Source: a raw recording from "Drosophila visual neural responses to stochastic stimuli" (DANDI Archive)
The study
The authors altered ion channel expression in single cell types of the Drosophila motion-detection circuit to ask how input timing sets the speed tuning of motion detection. T4 (light edges) and T5 (dark edges) are direction-selective; the amacrine cell CT1 is an inhibitory input to T4.

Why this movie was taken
It is one of many recordings comparing manipulated flies with genetic controls. This female carries RNAi against the calcium channel cacophony in CT1. T4 and T5 express GCaMP6f (brighter when calcium rises), imaged by two-photon (930 nm) in the optic lobe of the living fly. Left: fluorescence, fixed contrast. Right: dF/F against each pixel's 25th percentile in the clip, -66.5% (black) to +648.7% (white), dim pixels damped. Clip 0-59.69 s, 195 frames about 0.31 s apart, each averaging 4 raw frames (raw frames 1-780 of 12762; 13 Hz stated, a 3 Hz header taken as an error). Smoothed by 1 px. Stored frames appear already motion-corrected; 33 strongly shifted raw frames were moved back, so black margins and jumps can occur. Bleaching is uncorrected. The session included sine-wave gratings, but stimulus content and times in this clip are not stored. Stripes or uniform flicker are probably stray stimulus light. Scale unknown; the view may be rotated or mirrored.

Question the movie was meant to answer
How do T4 and T5 calcium signals behave during visual stimulation when cacophony is targeted in CT1?

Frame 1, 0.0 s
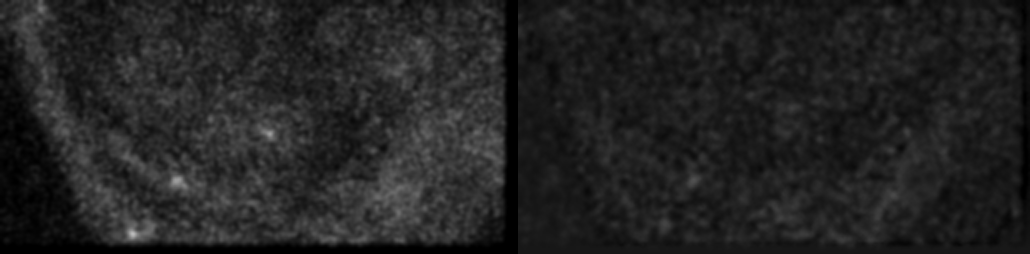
T4 and T5 compute motion column by column across the visual field. From other work, T4 dendrites sit in medulla layer 10 and T5 dendrites in the first lobula layer. Each cell compares signals from neighbouring points in space that arrive with different delays, and its axon runs to one of four lobula plate layers according to its preferred direction. GABAergic CT1 contacts the base of these dendrites [PMC7655108] through terminals in each column that work largely as independent units, supplying inhibition on the trailing side of T4's receptive field. Cacophony is the main presynaptic calcium channel at fly synapses, so its knockdown in CT1 should weaken or alter GABA release, leaving T4 less suppressed or differently timed. GCaMP6f reads out the consequence in T4 and T5 rather than in CT1 itself.

At present the population is close to resting calcium: the neuropil shows faint, diffuse GCaMP, and dF/F is low apart from very weak arcs following the tissue layers. The curved band along the tissue edge could be the rind of T4/T5 cell bodies, which lie in the lobula plate cortex [PMC6797552], with arbors inside it, but a single dim frame cannot establish this. The few brighter spots hardly stand out in dF/F, so they more likely mark dense or strongly expressing processes than active cells.

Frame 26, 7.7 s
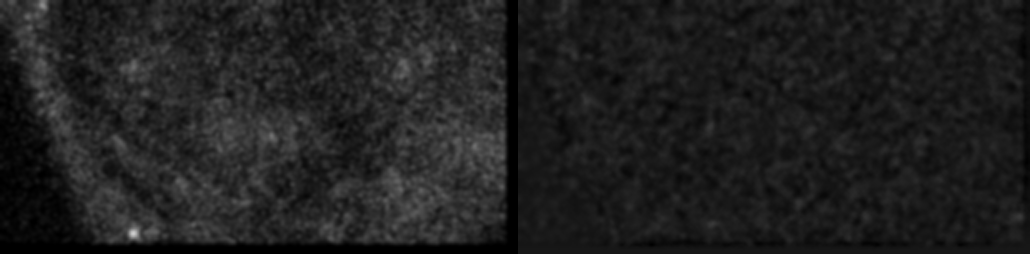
The T4/T5 population gives one weak, brief, general rise and then stays near resting calcium. GCaMP6f and dF/F peak at 0.3 s along the curved bands and are back to baseline by about 1.2 s; no column or layer shows a sustained rise afterwards. Other flies of this dataset, controls included, brighten at the same moment, so this is probably a visual transient as the display starts or changes. A local movement of this brain would not be shared.

The quiet that follows means that little effective motion reaches these cells, and that losing CT1 cacophony has not produced obvious runaway activity here. That is a weak test, because CT1 inhibition should matter most when excitation reaches T4's dendrites, and a constantly raised baseline would be hidden by dF/F.

The two spots inside the neuropil fade over the first few seconds, while the one at the tissue edge persists, as expression-dense structure would. GCaMP6f signals can decay within about a second, so the slow fading would need gradually falling calcium; slight focus drift or bleaching is equally plausible.

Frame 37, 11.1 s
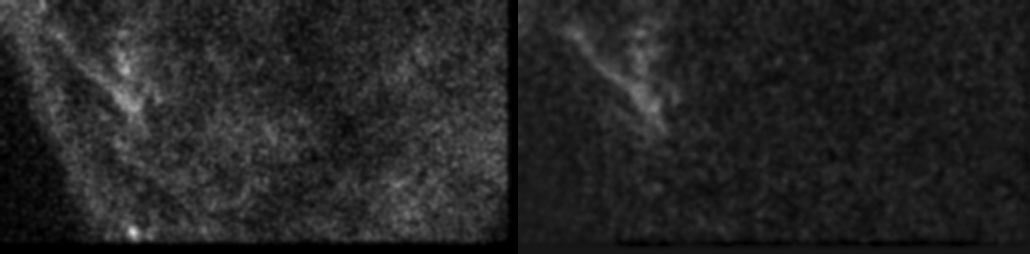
A small group of T4/T5 processes has switched from rest to strong calcium entry, while the rest of the population stays quiet. GCaMP6f is still at baseline at 10.5 s and shows a bare trace at 10.8 s. By 11.1 s it has risen in a thin strand running roughly parallel to the labelled tissue edge and in a patchier strand that meets it, with the strongest signal near the junction. The rise took about 0.6 s or less, which fits depolarisation opening calcium channels in these neurites. The persistent bright spot has not moved and the quiet tissue keeps its resting pattern in place, so neither a focus change nor a sideways shift explains it.

Because the columns are retinotopic, the locality probably means that an edge has reached a small patch of visual space. Faint light outside the tissue has been rising since about 10 s, as it would if a bright edge were entering the screen, so the responding cells are probably T4. Other flies, controls included, begin to respond within about a second of this time, which favours a scheduled stimulus over spontaneous firing. The strands could be fibres leading to terminals in the lobula plate. Whether weakened CT1 inhibition enlarged this response cannot be judged here.

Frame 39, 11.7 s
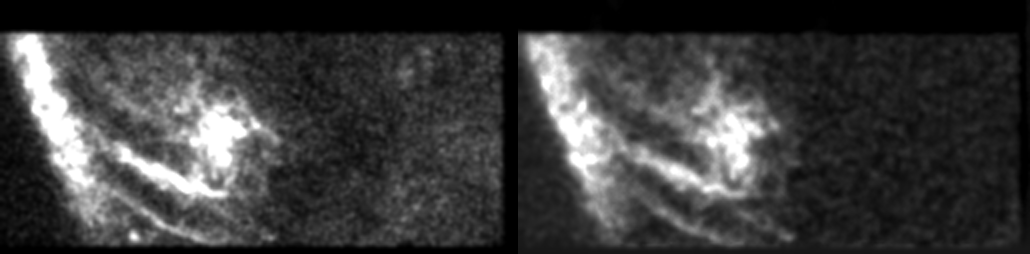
The T4/T5 response that began in a few neurites is spreading across neighbouring columns and becoming very strong. By 11.4 s, GCaMP6f has risen in one end of the curved edge band, an inner patchy arbor and a second strand beyond the first. By 11.7 s, more of the band and the inner arbor are near or beyond the display ceiling and a third, parallel strand has appeared, while the first has faded. This ordered, one-way recruitment fits a moving edge crossing retinotopic columns, so the local signal at 11.1 s was the start of a wider response. Flies of other genotypes in the dataset are crossed by a wave at this same time.

The edge band probably holds T4/T5 cell bodies, the strands their cell-body fibres or axons, and the inner patch lobula plate arbors; in other work the somata lie in the lobula plate cortex and their fibres cross the lobula plate [PMC6797552]. All three light up together, as parts of the same cells should.

The deeper neuropil stays quiet and keeps its usual pattern and place, so the brain has hardly moved. The lost strip at the margin probably comes from stored alignment that followed the bright activity. The knockdown's effect cannot be isolated here.

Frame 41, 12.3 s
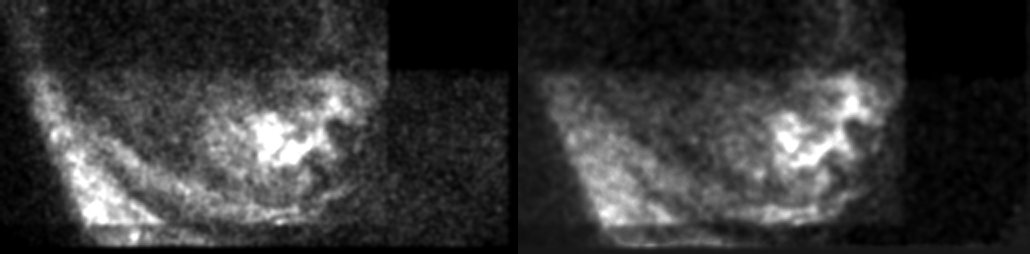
The wave of T4/T5 activity continues along the retinotopic map. At 12.0 s the strongest GCaMP6f along the edge band lies farther along it, toward the persistent spot, while the end that lit first has already fallen; the inner arbor has become a rounded, larger patch. By 12.3 s the whole band is dimming and the inner signal has moved on as a lobed arbor, with new curved strands beneath it. Each point stays above half its peak for only about 0.6 s, so the reshaping is fresh columns being recruited while those behind clear their calcium.

This frame averages moments placed at different positions, so its seams and dark margins blur and dim some structures. They probably come from stored alignment that followed the bright activity: the persistent spot and the tissue outline keep their usual positions, which a large brain movement would not allow. A small movement cannot be excluded.

A travelling response this orderly is what a moving bright edge should produce in T4, whose neighbours view neighbouring points in space. Since the wave is strong despite the CT1 knockdown, excitation of T4 clearly survives, but whether its size or timing has changed cannot be read from one fly.

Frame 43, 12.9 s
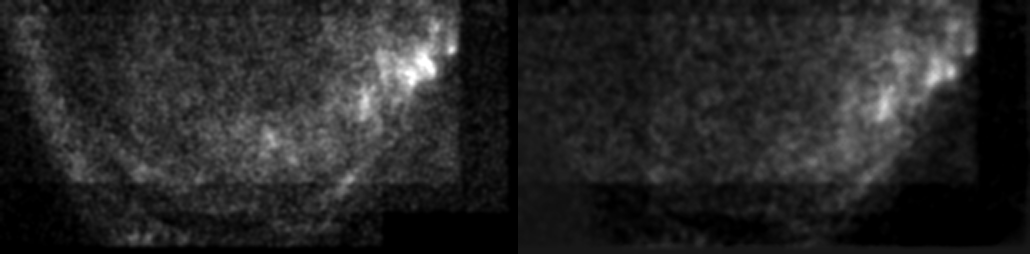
The T4/T5 wave has left the edge band and the first arbors and is now concentrated toward the far rim. The lobed arbor, near the display ceiling at 12.3 s, shrinks to small spots by 12.6 s and a faint one by 12.9 s, while the band falls close to its surroundings in dF/F. GCaMP6f can decay this fast once calcium entry stops and pumps clear the ion, and the arbor fades roughly in place, so this is the trailing side of the response. Partial frame coverage also dims the lower band.

Toward the opposite rim, a compact spot is strongest at 12.6 s and weaker at 12.9 s. The brighter cluster beyond it lies where there was no image data at 12.3 and 12.6 s, so its exact onset is unknown, but it was quiet at 11.7 s and continues the same path. The thin strand along that rim is probably a fibre bundle bordering the neuropil.

The moving edge has therefore probably crossed most of the visual space that these columns view. The seams and dark margins still come mainly from image alignment, and they limit how finely the order can be timed here.

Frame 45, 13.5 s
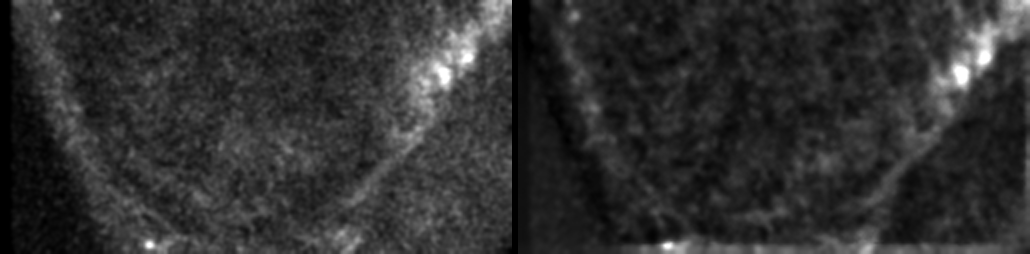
The T4/T5 wave has reached the columns at the far rim, where GCaMP6f is strong in a row of compact spots. The response there peaks at about 13.2 s, some 1.5 s after the far end of the edge band peaked, and it is still high at 13.5 s. The two brightest spots shift together with the edge band between 13.2 and 13.5 s, so they are the same structures displaced slightly in the image. The interior keeps its resting pattern once this small offset is allowed for, so the plane has not changed appreciably in depth.

The spots are probably swollen terminals or dense neurites that are high in calcium, and the thin strand running continuously into them fits a fibre bundle entering an arbor. Inside the neuropil, the patchy spots and haze of 12.9 s fade within about 0.6 s, as calcium is cleared behind the edge.

The sharp spot near the base of the edge band is probably the persistent, expression-dense one, carried onto pixels that are normally dim, which inflates its dF/F. The same offset exaggerates thin lines along the band. The size of this response cannot be compared with a fly whose CT1 is intact.

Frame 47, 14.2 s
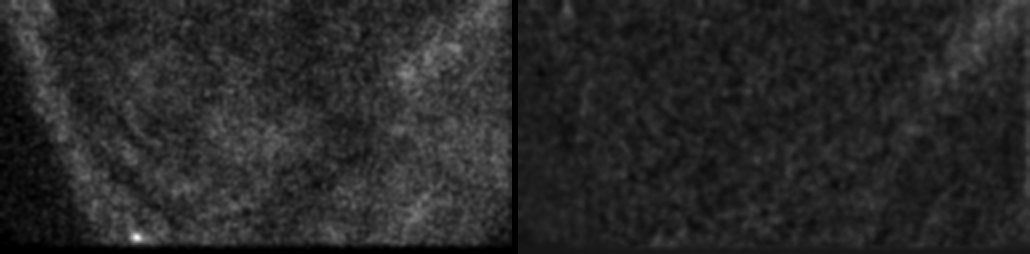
The T4/T5 wave has run off the far rim and the cells are returning to resting calcium. The terminals or neurites along the rim dim to about half by 13.8 s and leave only a faint patch by 14.2 s. GCaMP6f can fall this fast as calcium is pumped out. The adjoining fibre strand fades over the same time and gives way to a dark gap, the normal look of that zone at rest, so its brightness was probably calcium too. The remaining patch is likely lingering calcium in the last columns reached.

The image is still offset at 13.8 s and nearly back in place by 14.2 s, and the persistent spot loses its dF/F as it returns to its usual pixels. The interior matches its resting pattern in both frames, so the offset was a small sideways one, not a change of depth.

From first neurite to last patch, the response took a little over 3 s to cross the field, and each place was active for under a second. That is the behaviour of retinotopic cells passed by one edge. Light outside the tissue stays higher than before the wave, so the screen has probably been left bright. This does not show whether CT1's knockdown altered the response.

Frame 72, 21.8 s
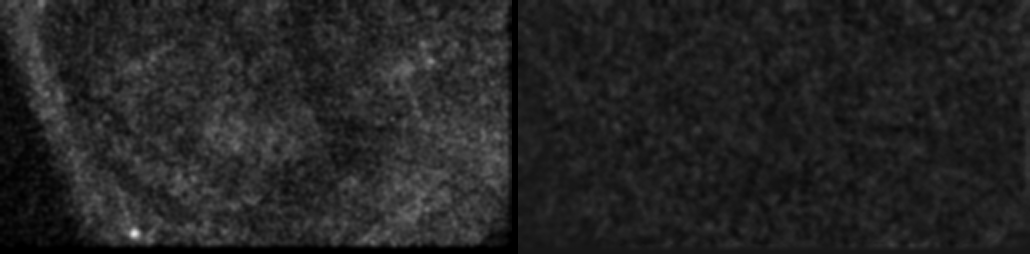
The T4/T5 population is back at rest and stays there: from 15.4 s onward dF/F is even, with no column or layer rising above frame-to-frame flicker. The last raised patch along the far rim is gone by 15.4 s, as calcium in the last columns is cleared, while a small, dim cluster there remains in fluorescence. That cluster is therefore probably resting GCaMP in denser arbors.

The whole field sits slightly higher than before the wave, but the empty area outside the tissue has risen by a similar amount and the lift has no layer pattern. It is therefore mainly stray light from a brighter screen rather than a sustained calcium load. T4 signals motion of an edge more than steady brightness, so a bright, unchanging scene should leave it quiet, as seen.

The edge band, the inner labelled area and the persistent bright spot all hold their places, and no lingering calcium rise suggests injury. The faint spots and strand in the rim cluster at 21.8 s have no matching dF/F rise, so they are not evidence of firing. With no edge moving, this quiet says little about CT1 inhibition beyond excluding large spontaneous activity.

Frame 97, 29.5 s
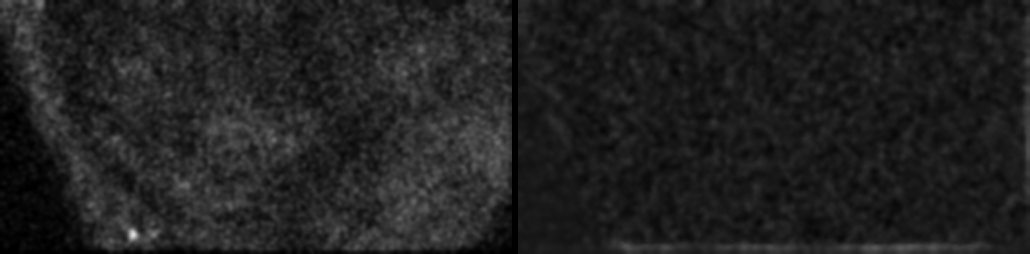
A second, much weaker wave crosses the T4/T5 population, in the same direction as the wave at 11–14 s. At 23.1 s GCaMP6f marks a compact spot joined to a faint oval outline just inside the edge band. By 23.4 to 23.7 s a broader patch of fine neurites or terminals is lit farther in, together with a short line at the lower margin. It fades by 24.3 s, when a faint patch appears beyond it, and the far rim rises slightly at 25.2 s. The persistent spot and the edge band hold their places, so this is calcium entry passing along the columns rather than movement.

Light outside the tissue falls over the same seconds, from about 21 to 28 s, so the screen is probably being darkened by a moving dark edge. In other work T5 carries dark edges and T4 bright ones [PMC5582866], so the responding cells are probably T5. Other flies in the dataset also respond at this time, which argues against spontaneous firing.

The response is about a tenth the size of the bright-edge wave. Other flies with the same knockdown respond to this edge more strongly relative to the bright one, so the weakness probably reflects which arbors lie in this plane, not CT1. Rest follows through 29.5 s.

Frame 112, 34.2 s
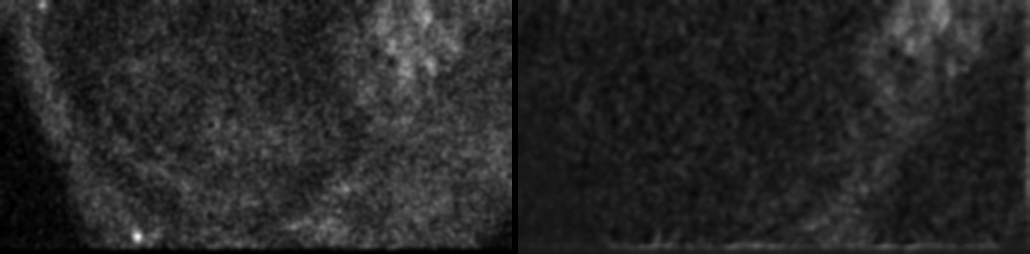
T4/T5 neurites near the far rim have begun a calcium response, ending the quiet. At 33.2 s dF/F is still even; a trace appears at the rim at 33.5 s and is clear by 33.8 s, with a few bright neurites where the curved band meets the lower margin. By 34.2 s GCaMP6f has risen in a patchy cluster toward the far rim and, more weakly, along a band curving from it. The edge band, most of the inner labelled area and the tissue beyond the curved band show little rise.

The response starts at the opposite side of the map from the two earlier waves, so an edge is probably entering from the other side of visual space. Light outside the tissue is starting to recover, which suggests a bright edge and therefore T4. Other flies in the dataset begin to respond at the far side at about this time.

The layer-like pattern could arise because axons with one preferred direction end in one lobula plate layer, but this layer's identity is a guess. The persistent spot and the resting pattern shift only slightly, so displacement explains little. Small spots in the same cluster between 30.2 and 32.6 s lack a clear dF/F rise, so they were not a reliable build-up.

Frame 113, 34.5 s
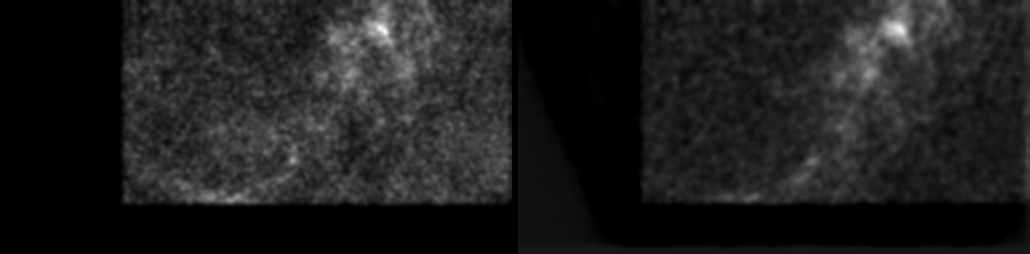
The T4/T5 response is strengthening and moving inward from the far rim. GCaMP6f now peaks in one compact spot within the far-rim cluster, with patchy signal trailing along the curved band and a thin strand near its far end. The centre of the active region has moved steadily away from the rim since 33.8 s, and the tissue on either side of the active stretch still shows little rise. This fits an edge crossing successive columns, in the reverse order to the waves at 11–14 s and 23–25 s.

Wide empty margins remove the edge band and the persistent bright spot from view, so displacement cannot be checked directly in this frame. They probably come from stored alignment that followed the bright cluster. The tissue was within a few pixels of its usual place at 34.2 s, and the position of the activity continues a path already under way, so a real brain movement need not be invoked. A small shift could still offset the cluster and strand slightly.

The compact spot probably marks terminals high in calcium, since it stands out in both fluorescence and dF/F. Stimulus direction probably sets which T4 subtypes respond, but no CT1 effect can be inferred here.

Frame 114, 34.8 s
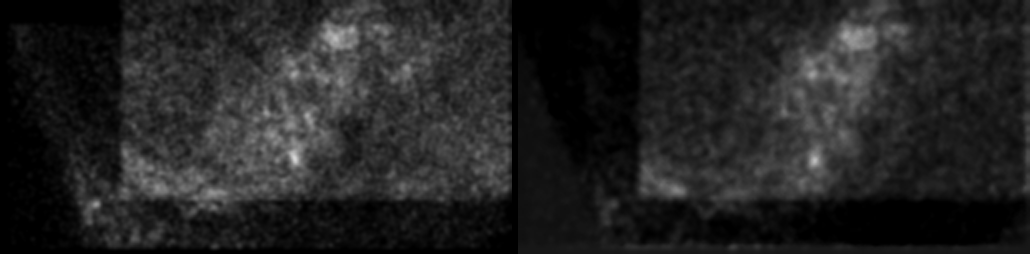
The T4/T5 wave has advanced again and now occupies the middle of the map. The compact far-rim spot gives way to a broader, dimmer patch lying nearer the edge band, while a patchy mesh of GCaMP6f fills the stretch between it and the lower margin. The spot at the end of the thin strand brightens almost in place. A rigid shift would move both spots together; columns ahead switching on while those behind clear their calcium gives exactly this mixture.

Dim tissue and a faint spot, probably the persistent one, reappear in the formerly empty margins, so this frame averages moments placed at different positions. That widens and dims spots, so the drop in peak signal need not mean a weaker response. The persistent spot is back close to its usual position where it can be seen.

The mesh stands out in dF/F as well as in fluorescence, and it is probably a layer of T4 terminals with raised calcium. It is set farther from the edge band than the arbors that were brightest at 12 s, which would fit a different lobula plate layer serving the opposite direction. The effect of the CT1 knockdown cannot be separated from normal T4 activity in this fly alone.

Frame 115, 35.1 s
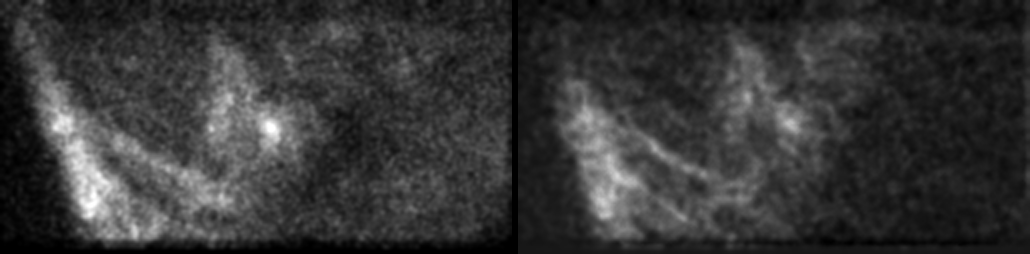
The T4/T5 wave has reached the near half of the map. The edge band is bright from the end beside the persistent spot to its middle, thin strands run inward from it toward a patchy inner arbor, and one compact bright spot lies in that arbor. The far rim has fallen back to baseline and the band's other end is still low, so the active zone is moving through the tissue in the reverse order to the wave of 11–14 s. The edge band was poorly sampled at 34.8 s, so its apparent 0.3 s rise cannot be timed closely.

This band, strands and inner arbor closely resemble the layout at 11.7 s, as expected when an edge crosses the same part of visual space again. The probable cell bodies of the band, their fibres and the arbors rise together, which is what calcium entry throughout the same neurons should give.

The empty margins have largely gone and the tissue sits within a few pixels of its resting place, with its resting pattern preserved outside the active zone. A change of depth is therefore unlikely. The compact spot stands out less in dF/F than in fluorescence, so dense labelling may explain part of its brightness. No CT1 effect can be separated from this.

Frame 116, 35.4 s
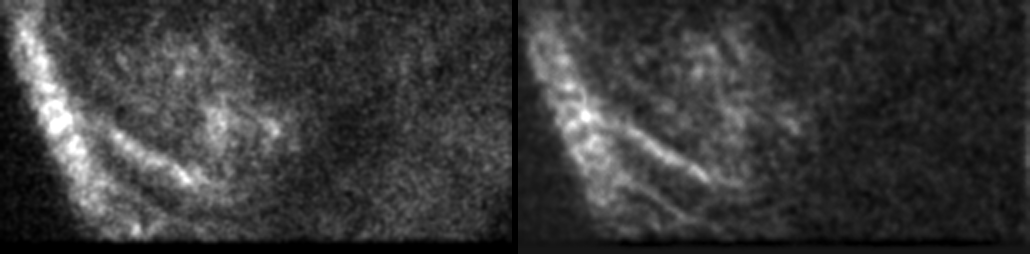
The T4/T5 wave is travelling along the edge band. The strongest GCaMP6f now lies farther along it, away from the persistent spot, while the end that was brightest 0.3 s earlier dims. The strand running inward is crisper and beaded, but the inner arbor becomes a more diffuse, rounded patch and its compact spot fades. Along the band this is the opposite order to 11.7–12.0 s, when activity ran toward the persistent spot, so the edge is sweeping visual space in the other direction. Displacement would not reverse the order, and the resting tissue has shifted only slightly.

The sharper band resolves into clumps, at least one ring-like with a dimmer centre. These are probably cell bodies with GCaMP around darker nuclei, which makes the strands cell-body fibres; in other work T4 and T5 somata lie in the lobula plate cortex and their fibres cross the lobula plate [PMC6797552]. Swollen neurites remain possible.

The somata themselves fill with calcium, so strong drive in the dendrites and axons apparently spreads through these small cells. Neighbouring cells in the band may belong to subtypes with opposite preferred directions, since the same stretch responds to both sweeps. The knockdown's contribution stays unknown.

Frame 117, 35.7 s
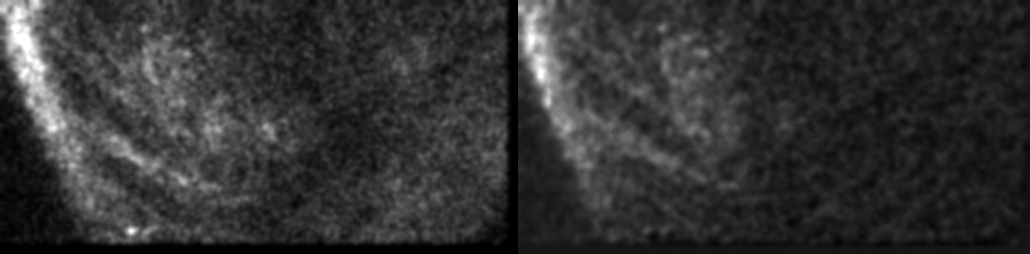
The T4/T5 wave is at the last end of the edge band, and GCaMP6f is falling back over most of the inner tissue. The band is brightest toward the end away from the persistent spot, about 1.5 s after the far rim peaked, much as the first bright wave took about 1.5 s in the other direction. The inward strand dims sharply in dF/F yet keeps nearly the same course, and the finer strand beside it almost disappears. Fading in place fits calcium being cleared from these fibres after the edge has passed.

The whole tissue is shifted outward by a few pixels but keeps its resting pattern, so the plane has probably not changed. Part of the dF/F peak along the outer margin comes from this shift, because bright tissue then covers normally dark pixels; the fluorescence rise itself is real.

The ring-like profiles are less distinct here than 0.3 s earlier, although small dim-centred ones can still be made out, so cell bodies remain the likely content of the band. The compact persistent spot is near its usual place. The CT1 knockdown has not prevented strong responses to either direction, but its quantitative effect is unreadable.

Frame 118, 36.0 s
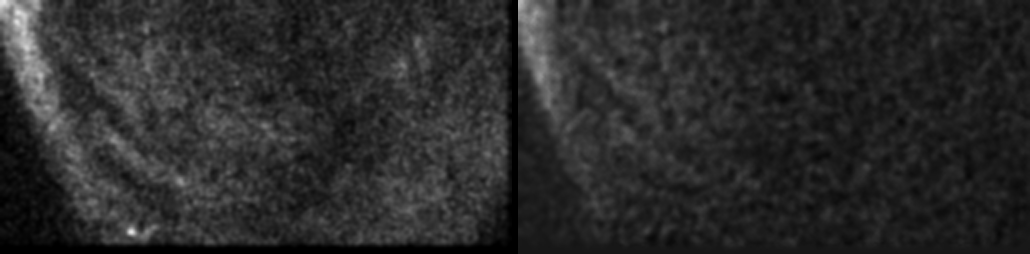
The T4/T5 tissue is nearing its resting state as the wave leaves it, with GCaMP6f falling along the edge band and over the inner neuropil. The persistent spot stays sharp and in place, yet the band loses nearly half of its dF/F in 0.3 s, so calcium clearance is the best explanation; GCaMP6f can decay this fast. The band's far end, the last part reached, keeps the largest rise.

The inward strand remains visible in fluorescence and still lies above baseline in dF/F, so its calcium has not fully recovered. Dim far-rim spots like those at 21.8 s reappear without a dF/F rise, which fits resting anatomy.

Small dim-centred profiles are visible in the band, consistent with cell bodies whose nuclei hold less GCaMP.

Light outside the tissue is again at the higher level seen after the first bright wave, so a bright edge has probably filled the screen a second time. Nothing here isolates the CT1 knockdown.

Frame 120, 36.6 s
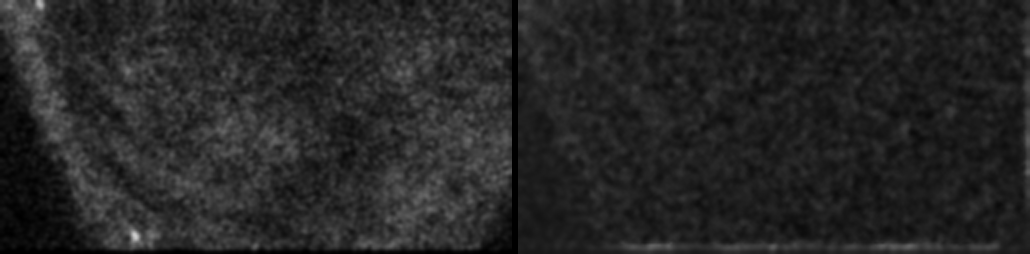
The T4/T5 tissue has come back to its resting state, about 3 s after the first trace of this wave at 33.5 s. GCaMP6f along the edge band falls to a weak dF/F remnant at 36.3 s and almost none by 36.6 s, while the persistent spot stays nearly in place. The last part of the band to respond is the last to recover, so calcium extrusion and GCaMP6f unbinding explain this decay. A faint inner patch at 36.3 s is also gone by 36.6 s, and the inward strand blurs into its surroundings. The thin bright lines along the frame's margins come from image coverage, not cells.

The two bright waves had similar layouts and took similar times to cross, but ran in opposite directions and left the cells at rest afterwards. The second wave's arbors lay farther from the edge band than the first's over most of the map. Lobula plate layers separate preferred directions in other work [PMC5582866], so the two sweeps probably drove T4 subtypes ending in different layers.

Other flies, controls included, show the same pair of sweeps at the same times, which a chance body movement would not produce. Normal direction order thus survives the knockdown, but response size cannot be compared between flies.

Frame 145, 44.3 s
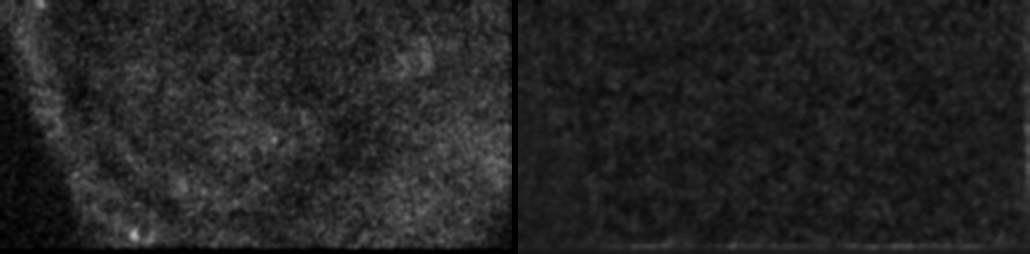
The T4/T5 population stays at rest after the second bright wave, with no column or layer rising above flicker in dF/F through 44.3 s. The last excess along the edge band disappears into its surroundings by about 37.5 s, within the time GCaMP6f needs to decay, so no slow calcium tail remains. The whole field, including the area outside the tissue, stays a little brighter than before the wave, as it did from 15 to 21 s. That points to stray light from a bright screen, not raised calcium.

The far-rim cluster is distinct at 37.8 s, fainter around 40.6 to 43.1 s and clearer again at 44.3 s, without a matching dF/F rise. It is therefore probably resting GCaMP in dense arbors, seen more or less clearly with noise and tiny focus changes. The persistent spot holds its place.

T4 and T5 answer changes carried by motion, so silence under a bright, unchanging scene is the expected state. Seven quiet seconds show no lasting calcium load and no obvious disinhibited firing, but without a moving edge they do not test CT1's inhibition of T4.

